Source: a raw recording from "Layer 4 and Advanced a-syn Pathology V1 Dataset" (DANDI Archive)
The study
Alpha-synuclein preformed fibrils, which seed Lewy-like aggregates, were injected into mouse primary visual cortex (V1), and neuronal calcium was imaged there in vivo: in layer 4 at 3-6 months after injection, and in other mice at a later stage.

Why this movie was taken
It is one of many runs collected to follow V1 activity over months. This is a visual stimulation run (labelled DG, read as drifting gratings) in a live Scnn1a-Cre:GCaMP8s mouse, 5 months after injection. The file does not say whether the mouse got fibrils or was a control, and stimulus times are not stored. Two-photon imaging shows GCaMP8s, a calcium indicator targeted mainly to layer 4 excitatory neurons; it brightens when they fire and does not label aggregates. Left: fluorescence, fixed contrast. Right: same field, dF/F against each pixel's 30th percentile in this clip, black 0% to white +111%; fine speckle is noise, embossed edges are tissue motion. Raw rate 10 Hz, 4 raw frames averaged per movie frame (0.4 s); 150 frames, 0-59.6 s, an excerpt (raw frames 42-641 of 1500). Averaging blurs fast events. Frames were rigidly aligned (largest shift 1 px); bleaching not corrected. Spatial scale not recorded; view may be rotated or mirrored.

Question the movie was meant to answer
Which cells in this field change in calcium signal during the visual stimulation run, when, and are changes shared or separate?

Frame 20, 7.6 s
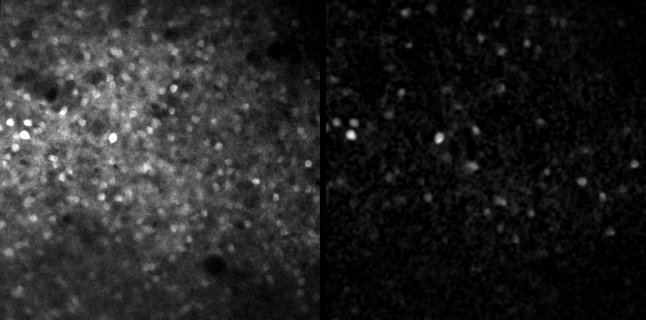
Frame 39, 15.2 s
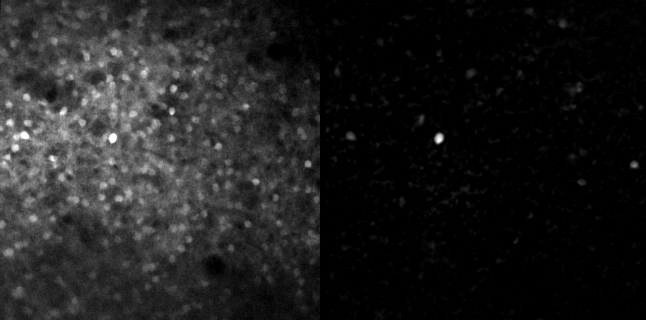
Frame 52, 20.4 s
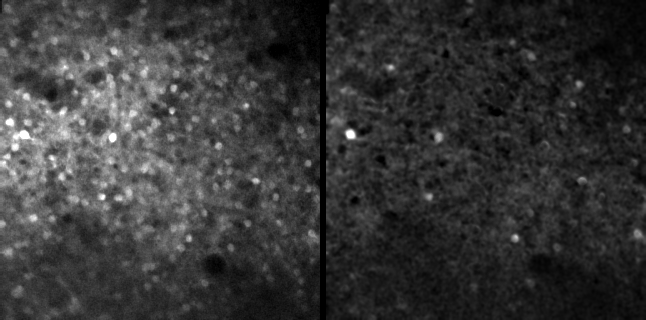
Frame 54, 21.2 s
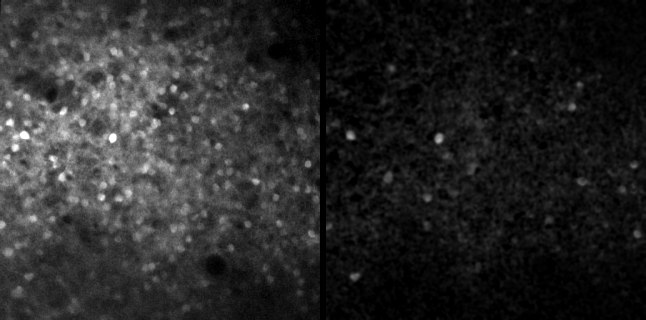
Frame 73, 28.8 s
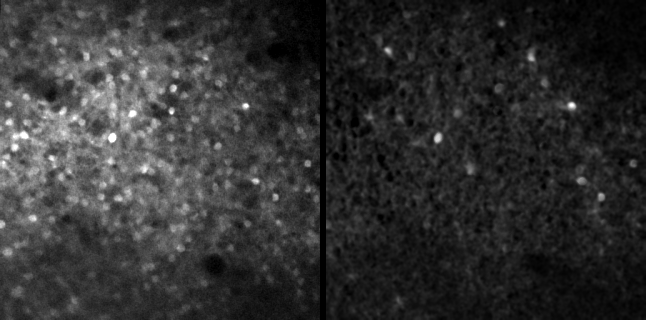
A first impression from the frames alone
Angular cell returns at intervals of roughly 17-19 s, including a weak episode the notes missed. Seen: calcium appears at the same site near 3 s, near 21.6 s and at 57.6-58.0 s. The contact sheet also shows a weak rounded signal there at 38.8 s, which the notes do not report. The gaps are about 18, 17 and 19 s. Some episodes show short processes filled with calcium. Inference: this could be a slowly repeated preferred stimulus, an infraslow state cycle, or intrinsic burst timing. Four events, one weak, could look regular by chance, and only a subset of frames is shown here.

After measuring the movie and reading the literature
Brain cell's apparent 18-second rhythm is not established
A neuron in mouse visual cortex lit up clearly three times and weakly once in a minute, but its even spacing appears only if the weak event is chosen over equally large neighbours, so a slow rhythm is not shown; one minute is too short to rule one out.

What cannot be tested comes first: stimulus times are not stored, the other 90 s of this run were not available, and the cell could not be found again in the same mouse.

The cell is real. An angular soma brightens near 3 s, 21.6 s and 58 s, by about 0.60, 0.50 and 0.45-0.52 against noise of 0.047. These three of the four listed events survive all twelve measurement settings, with residual image shift under half a pixel. Processes fill at 3 s and 58 s but not measurably at 21.6 s.

The fourth event is weak. At 38.8 s the cell rises by 0.15-0.23 while the surrounding neuropil also rises. It is probably a small event of this cell, but features at 7.2 s and 19.2 s, on the flanks of strong events, are as large, and its map is no more cell-like than some quiet frames.

That choice makes the rhythm. By peaks the gaps are 18.8, 17.2 and 19.2 s; random events would be this even with probability 0.0065. By first onsets they are 16.4, 20.0 and 19.2 s. When the four largest separated peaks of every active cell are taken by one rule, 0 of 79 cells in this field are as even, and 3 of 475 across six movies, the chance rate. The three strong events alone are unremarkable (p = 0.46). Against me, only 3 of 97 active cells have an autocorrelation as high near 18 s, and three cycles in a minute cannot exclude a slow rhythm.

A different rhythm is seen: activity onsets recur every 4.0 s in four of five grating runs and not in the single spontaneous run, from another mouse. Motion regression leaves it intact; it is weaker in the second half of this movie and missing in mouse 1780. That it is the grating cycle is inference. This cell follows the other cells only weakly (r = 0.27, p = 0.022).

A recurring preferred grating should make the field look alike at the four events. It does not (p = 0.44-0.66), but planted repeats show that the test misses them unless about a fifth of cells respond strongly, so this rival stays open at about 0.15.

The best reading, at about 0.7, is ordinary sparse visual activity with chance spacing. The nearest paper opened reports that about 90% of mouse layer 4 neurons respond to gratings. Nothing new is established, and nothing here bears on synuclein, because the treatment is unknown.

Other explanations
1) Preferred grating recurring in a sequence: about 0.15. For: the 4 s rhythm; onset gaps of 16.4, 20.0 and 19.2 s are near 4-5 such cycles. Against: patterns of the 95 other cells at the four event cycles are no more alike than at other cycles (mean correlation -0.097 and -0.068; rank p 0.66 and 0.44). This is weak evidence: with planted repeats the test found 12 of 12 only when at least 20% of cells shared a strong response, 3 of 12 at 10%, and 0 of 12 at 5%. 2) Infraslow state cycle of 17-19 s: about 0.07. For: this cell's autocorrelation, 0.29-0.37 at 17.6-19.2 s. Against: no such peak among the top population onset periods. The 60, 30, 20 and 15 s powers of the cell-trace spectra are clip-length harmonics and occur in the spontaneous run too. 3) Intrinsic burst timing: about 0.05; cannot be tested with 3-4 events. 4) Motion or haze as the source of the strong events: about 0.02; of the 38.8 s event: about 0.3. 5) Bleaching or display scaling: rejected; strong events occur at both ends and were measured from the fixed-contrast panel.

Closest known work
Nearest opened: PMC7092962 (passages): about 90% of mouse V1 layer 4 neurons respond to drifting gratings, mean preferred response 28.9% dF/F; same: grating-driven layer 4 calcium; differs: no synuclein study, 6.5 s stimuli with 13 s blanks, no event-interval analysis in the passages read. PMC6971207 (opened, passages): Scnn1a-Cre layer 4 imaging, gratings of 3 s with 5 s gray; same cell class, different indicator, timing and question. PMC8643497 (opened, passages): fibril-seeded mice, S1 layer 2/3, raised activity and whisking-related synchrony; different area, layer and seeding site. PMC11785254 (opened, one passage): cortical hyperexcitability after fibrils; no visual-cortex rhythm seen. PMC11968106 (abstract only): 0.01-0.03 Hz rhythm in dentate gyrus in NREM sleep; that band excludes 17-19 s. PMC10238096 (abstract only): arousal-state signals in awake cortex. Left as new: nothing established.

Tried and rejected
Re-identifying the cell in rec_16238786 and rec_16238780: weak registration (0.35 and 0.20), predicted site at the field edge, no convincing match. Inferring grating identity from population patterns: the most alike cycles were mostly neighbours (8 and 9), so this showed slow state, and planted repeats showed low power. Could processing produce the 4 s rhythm? 4 s is ten movie frames, and motion is not a consistent source: motion-speed power at 4 s was below or near the median in main and rec_16238786 but raised in rec_16238780 (5.6 times median), rec_16238879 (3.1) and rec_16239300 (2.4, which lacks the rhythm); regression left the rhythm in all four. Four-frame averaging could alias a fast periodic signal; that cannot be excluded without the raw frames, though the spontaneous run, processed alike, has none. Averaging blurs onset times by up to 0.4 s, and the excerpt cuts off the first event. A check crashed at its registration step, redone in a check.

